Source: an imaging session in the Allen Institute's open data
# Two groups of motor cortex cells divide the rewards by where a water spout stops

This mouse was meant to learn to control one neuron in its motor cortex, and during this half hour it did not. The failure left behind a useful experiment. The water spout that the neuron drove came to rest at slightly different places on different trials, and the neuron's neighbours behaved very differently at each.

When the spout stopped just inside the rewarded range, one group of cells became strongly active for several seconds. When it came about 0.7 mm closer, that group stayed nearly quiet and another took over. The water was the same and the licking rhythm was the same, yet the division held on all 42 rewarded trials. Averaged together, both groups would pass for reward cells. Trial by trial, they seem to describe where the spout is, or what the mouse must do to reach it.

## The circuit and the task

The recording covers 23 cells, chosen by the experimenter, 125 µm below the surface of primary motor cortex in a five-month-old male mouse. This is the top of layer 2/3, whose excitatory neurons combine sensory and other long-range input and pass it to the deeper output layers. These neurons carried the calcium indicator GCaMP6s and were imaged about 19 times a second. Activity is given as the percentage rise in fluorescence above a cell's baseline (ΔF/F), a slow and nonlinear stand-in for spiking that includes some background glow from surrounding tissue.

One cell, the conditioned neuron, was wired to a motor. While its fluorescence exceeded a threshold, the spout advanced in steps of 0.685 mm, faster for a brighter signal. Nine steps within ten seconds of a start cue brought the spout into the rewarded range, where a lick released water and stopped the motor. Otherwise the trial was a miss. The spout then stayed put until it was withdrawn, just before the next cue. Its positions here are counted from the motor's step commands.

The session held 125 trials in 30 minutes, with rest recordings before and after. A light came on for about 2.5 seconds at time-out or two seconds after reward, and its small leak into the images was subtracted. The protocol calls it photostimulation. Whether this mouse carried a light-sensitive channel is not recorded, so an effect on learning cannot be excluded. No pupil or body video was available, and the mouse's earlier training is unknown.

In the published version of this task, mice typically raise the conditioned neuron's activity and their success rate within tens of trials, while most surrounding cells change little (Daie and colleagues, 2026, bioRxiv preprint).

## 1. The conditioned neuron did not learn, and noise did much of its work

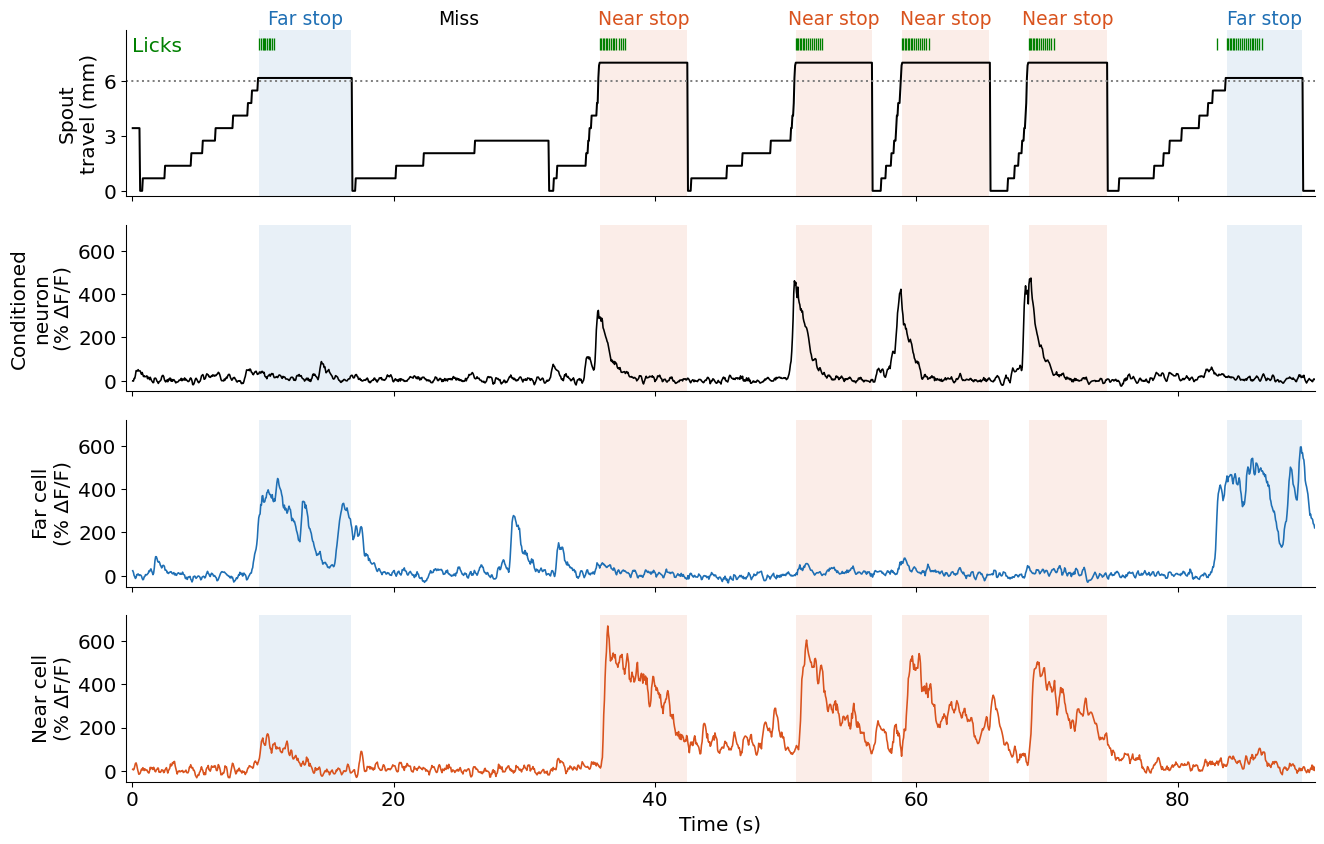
The seven consecutive trials above show the two ways the spout could arrive; the dotted line marks the start of the rewarded range. Sometimes the conditioned neuron burst and the spout rushed in. At other times the neuron was almost flat and the spout crept forward anyway.

Bursts, meaning events that at least doubled the cell's fluorescence, came about once a minute. They lasted about a second at half height, and the largest reached about 500%. They were no more frequent in the task than at rest before it (2.3 per minute) or after it (1.1 per minute). Nor were they reliably timed to be useful: 20 of 29 began while the spout could be moved, a period that filled 60% of the session (p = 0.45).

The mouse earned 8, 11, 7, 9 and 7 rewards in successive blocks of 25 trials, a success rate of 34%. Neither success nor the neuron's mean activity showed a trend.

The creeping came mostly from measurement noise. The threshold lay only about 1.5 noise standard deviations above the cell's quiet level. During quiet stretches 8.6% of images crossed it, close to the 6.9% expected from noise alone. Some 72% of steps toward the rewarded range occurred with the cell below 50%, and 23 of the 42 rewards arrived without a burst.

Noise alone would give about five steps, the median on misses, but very rarely nine. On rewarded trials without a burst the cell averaged 15%, against 6% on misses, so small spike-driven signals or background glow finished the job.

Such easy water may have weakened the link between bursting and reward, but that is only a guess. Bursting still paid: nine in ten trials with a burst were rewarded, against one in five of the rest. Mice also learn the published task with a lower threshold, the cell's median resting fluorescence.

## 2. Two groups of cells divide the rewards between them

A slow approach ended after exactly nine steps, at 6.2 mm of travel. This "far stop" occurred on 27 trials. A fast approach added at least one more step before the first lick and ended at 6.9 to 7.0 mm, the limit of travel. This "near stop" occurred on 15 trials, scattered through the session.

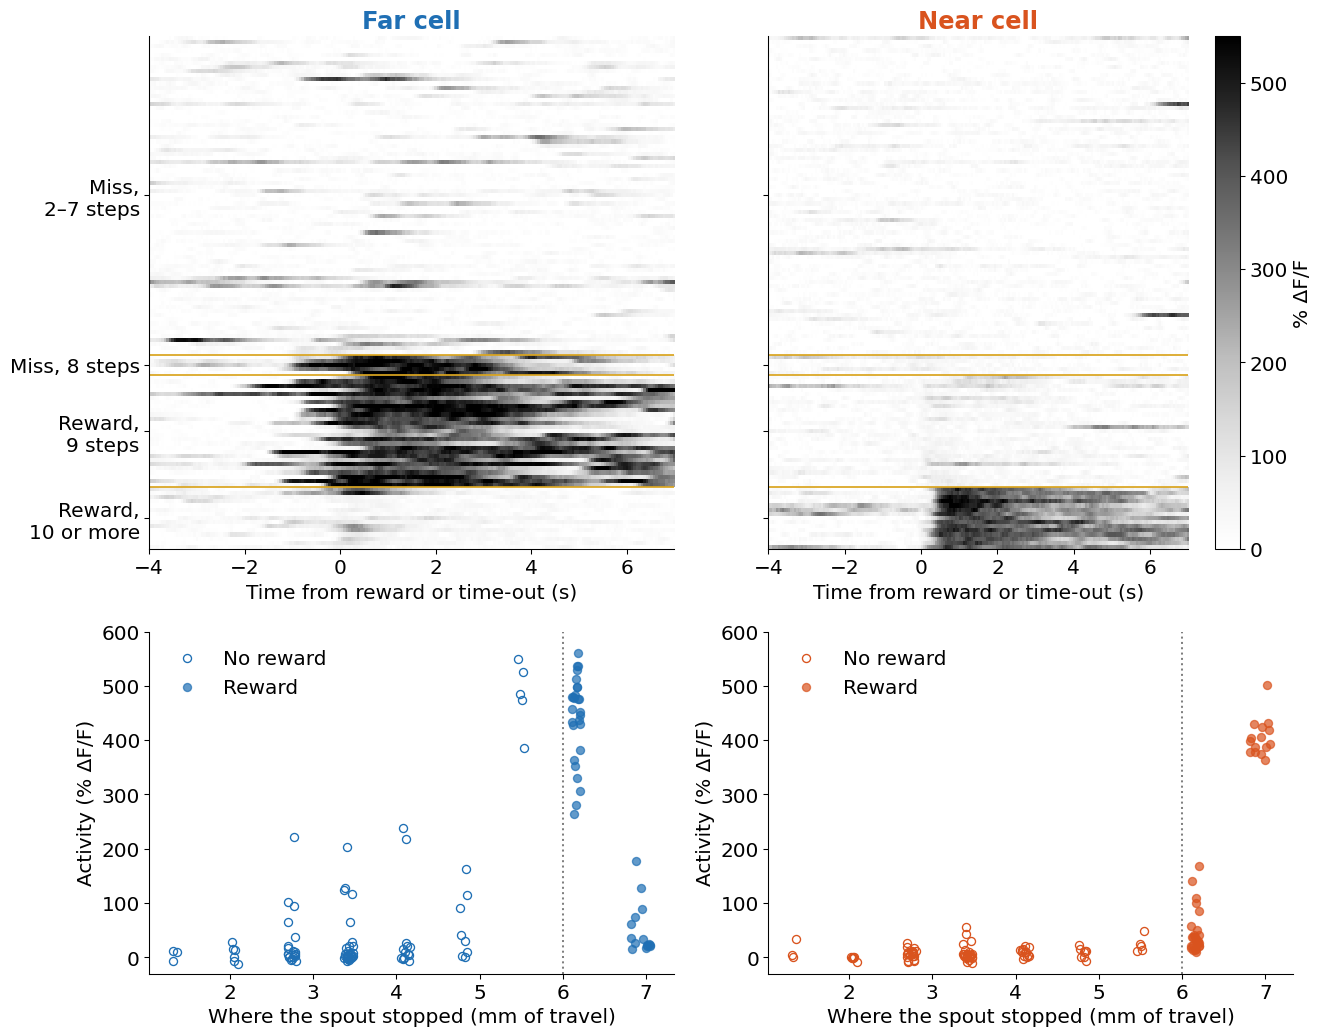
The upper panels show the trials for the two most selective cells, sorted by where the spout stopped. The lower panels give each trial's activity from 0.5 to 3 seconds after reward or time-out.

The leading far cell averaged 441% after far stops and 51% after near stops. The leading near cell did the reverse, with 46% and 405%. Neither cell's responses overlapped between the two kinds of trial. Across rewards the two cells were anticorrelated at −0.91. Their preferred responses were almost identical in the first and second halves of the session, so the division was not learned that afternoon.

The division extended well beyond this pair. Of the conditioned neuron's 22 neighbours, nine were significantly more active at far stops and three at near stops, allowing for the number of cells tested. A second far cell gave 215% against 27%, and a second near cell 144% against 33%. The neighbours identified the stop on all 42 trials when each trial was held out in turn, even with the two leaders removed. Activity just before the start cue identified only 25, no better than always guessing "far".

Not every cell took sides. One responded about equally at both stops (51% and 45%) and peaked a quarter of a second after reward. It gave 44% when the spout stalled one step short and no water came, so it probably follows licking or arousal more than reward.

Simple explanations do poorly. The mouse licked at 8.3 Hz at the start of both kinds of bout, with a median of 14 contacts at far stops and 16 at near stops. The brain shifted in depth slightly more at far stops, by about half a micrometre. However, brain motion identified only 30 of the 42 stops, and about three quarters of each leader's preference remained after accounting for motion and lick count. A general rise in arousal or background glow would move the two groups together. No cell appeared to be recorded twice.

The probable mechanism is that the two groups receive different sensory or movement-related input. Local inhibition could sharpen the contrast, and so could the indicator's nonlinearity. Within either kind of stop the leaders were not anticorrelated, so nothing here shows that they inhibit each other.

## 3. The far cells answer a nearby spout, even without water

Misses separate position from reward, because time ran out with the spout stranded at various distances. With the spout at five steps or fewer, the leading far cell fired only in occasional bouts and averaged 25%. At six steps it averaged 42%, and at seven 57%. On the five misses that ended at eight steps, one short of reward, it averaged 484%, as much as at far stops. The second far cell was more active on these dry trials (377%) than when water came (215%). The leading near cell stayed at 24%.

The tongue touched the spout on three of those five misses. On the other two it never did, and the far cell still exceeded 500%. Neither water nor tongue contact was required. Movement may have been, since the brain shifted about as much on these five trials as during drinking.

The cell's activity followed individual steps. Each of the first six added less than 20 percentage points on average. The seventh added 96, and the eighth added 237, with the rise starting about 0.2 seconds after the command. On four near-stop trials the far cell rose above 250% as the spout passed through this range, then subsided once the spout had come closer. Its sustained response was thus confined to two adjacent spout positions, with quiet on both sides.

The near cell came on later. It reached half its peak 0.3 seconds after reward, whereas the far cell did so 0.4 seconds before reward. Because every near stop was rewarded, this session cannot tell whether the near cell also works without water.

Other work offers two candidate mechanisms. Neurons in whisker sensory cortex can be tuned to a particular distance between the snout and a wall (Sofroniew and colleagues, 2015, eLife), and the published version of this task has a pole on the spout that the whiskers can feel. Motor cortex could inherit such tuning. Alternatively, the cells could reflect the action, as neurons in tongue and jaw motor cortex encode lick direction (Mayrhofer and colleagues, 2019, Neuron).

My guess is that the far group accompanies stretching for a barely reachable target. The near group may reflect a different posture, or touch on the lips, since the published task starts the spout just 7 mm from the mouth. The first rewarded contact always came within 0.2 seconds of arrival, which suggests that the mouse was often already licking at the air.

## 4. Position explains the switch somewhat better than the burst does

The strongest rival explanation is that a near stop needs a fast approach, and a fast approach needs a burst. The near cells might be responding to the conditioned neuron itself, to the spout's speed, or to the surprise of sudden water.

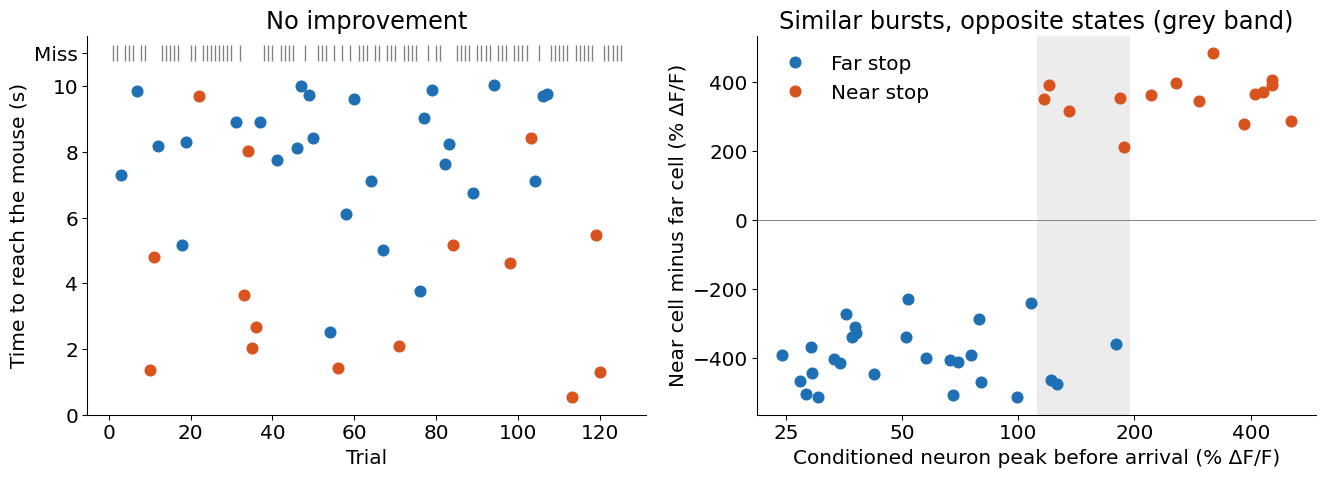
The left panel shows the lack of improvement, and also that near stops came sooner, at a median of 3.6 seconds against 8.2. The right panel shows that they followed larger events in the conditioned neuron, with a median peak of 294% against 51%.

Eight trials allow a direct comparison, because their bursts were of similar size, between about 115% and 190%. Three ended at the far stop and produced the full far pattern. Five ended at the near stop and produced the full near pattern. Beyond this range, larger bursts made the near pattern little stronger.

Burst size predicted the pattern on 38 of 42 held-out trials and the speed of the last steps on up to 40, while final position matched all 42. Together with the stranded spouts, this favours position. The margin is small enough to be chance, however, and position was never varied independently. For the near cells, speed or surprise remains possible. Far stops also allowed early tongue contacts (17 of 27 trials, against none of 15), but the far cell was just as active on far stops without them.

## 5. The activity outlasts drinking, but does not change the next outcome

The last tongue contact came a median of 2.0 seconds after reward, and the spout was withdrawn at 6.8 seconds. The two leading cells bridged this gap, though the far cell often sagged and fired again. Their average responses took 5.4 and 4.7 seconds to fall by half, whereas the conditioned neuron's large bursts halved in 0.6 seconds. Such slow decline points to continued firing, beyond the indicator's own decay.

In the last second before withdrawal, the far cell still exceeded 100% on 22 of its 27 trials, and the near cell on 13 of its 15. Most other members of each group dropped out sooner, with half-times of roughly one to three seconds.

The spout remained in place throughout, so lasting touch or a held posture would be enough to explain this. It need not be a memory sustained within cortex. The light came on during this period, but it recruited neither cell on ordinary misses.

Only the two leaders carried a clear trace of their own stop into the next trial. One to four seconds after the cue, the far cell averaged 78% following a far stop and 23% following a miss. The near cell averaged 69% following a near stop and 15% following a miss. The fading indicator explains roughly half or more of this excess. The rest came from further activity on some trials, as after the first near stop in the opening figure. Success was unaffected, at 36% after a reward and 33% after a miss.

## 6. Single steps of the distant spout reach the circuit

Steps driven by noise arrive at times the mouse can hardly predict, which makes them a natural probe. There were 344 isolated steps with the spout still out of reach and the conditioned neuron quiet.

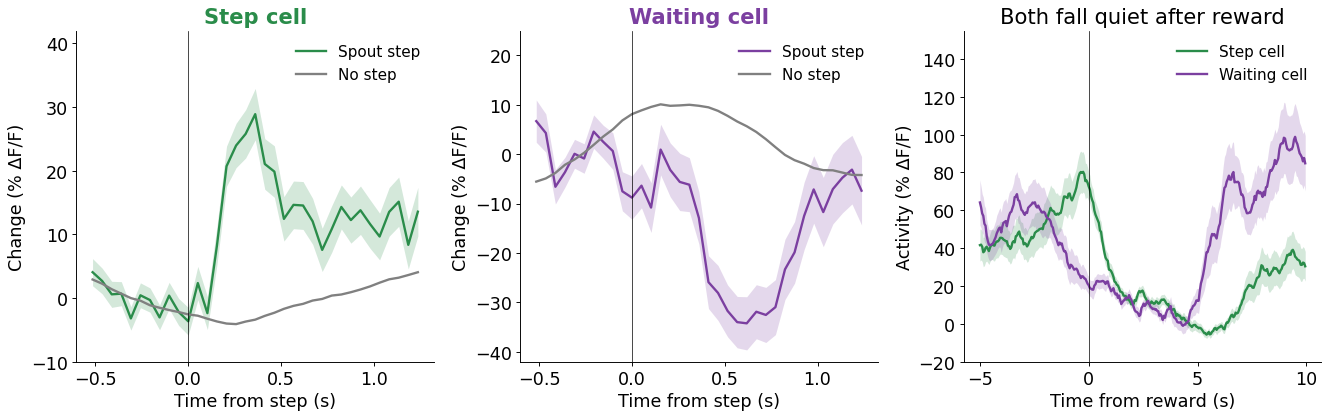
Twelve of the 22 neighbours behaved differently after these steps than at comparable moments without one (grey traces, which drift as cells recover from earlier steps). Most changed by only a few percent, which background glow or a flinch could produce. Two cells stood out, in both halves of the session.

A "step cell" began to rise about 0.15 seconds after the command and peaked at 29% near 0.35 seconds. It answered the first step of an approach about as well as the sixth (23% and 32%), so it reported movement with little regard to distance. It was unreliable on single events: only 19% of steps gave a rise beyond what occurred at 5% of comparison moments. Threshold crossings between trials, when the motor was idle, did not excite it. The response therefore depended on the spout moving, through its sound, its touch or the mouse's reaction.

A "waiting cell", the most active in the sample, did the opposite. Its fluorescence fell by 34 percentage points about 0.6 seconds after a step and had largely recovered by one second. The dip was a loss of ongoing activity and did not take the cell below baseline. Brief inhibition, or the interruption of some ongoing movement, would fit.

Feedback about the spout was thus reaching this patch of cortex within a fraction of a second, although most steps said little about the conditioned neuron.

## 7. Waiting resembles rest, until the spout arrives

Most cells were sparsely active. Counting time spent above 75%, the median cell was active for 4% of the task, with a range from 0.5% to 29%.

The spout's arrival changed which cells held that activity. Seventeen cells rose significantly after reward, though the smallest rises may be background glow. The two that fell were the step cell and the waiting cell. The waiting cell was active 39% of the time while the mouse waited through a miss, but only 1.4% of the time in the four seconds after reward. Its decline began during the final approach, and it typically resumed 6.7 seconds after reward. Water was not needed, for it dropped to 6% on the five misses at eight steps. The light did not silence it on other misses.

The step and waiting cells were also the two most active at rest, at 10% to 19% of the time. The far and near cells were then almost invisible. The leading far cell was active 24% of the time in the task, against about 2% before and after. The leading near cell was active 11% of the time, against less than 1%. Another cell showed the reverse, with 1% in the task against 7% before and 4% after. The return toward earlier levels argues against slow drift. These contrasts probably reflect what the mouse was doing.

## What this session adds

In this one mouse, upper-layer motor cortex registered single steps of a distant spout, responded strongly as it came within reach, and used different cells at two stops less than a millimetre apart. The cells were hand-picked, so their proportions do not describe the whole area. Whether they encode touch, posture or tongue movement would need video and deliberate placement of the spout.

The result also bears on brain-computer interface experiments in general. On a rig like this, a stronger burst changes where the spout stops, and so changes the sensations and movements that follow. A mouse that learned to burst should shift from far stops to near stops. Its cortex could then appear to have reorganised its response to reward, even if each cell kept exactly the preference it had before.

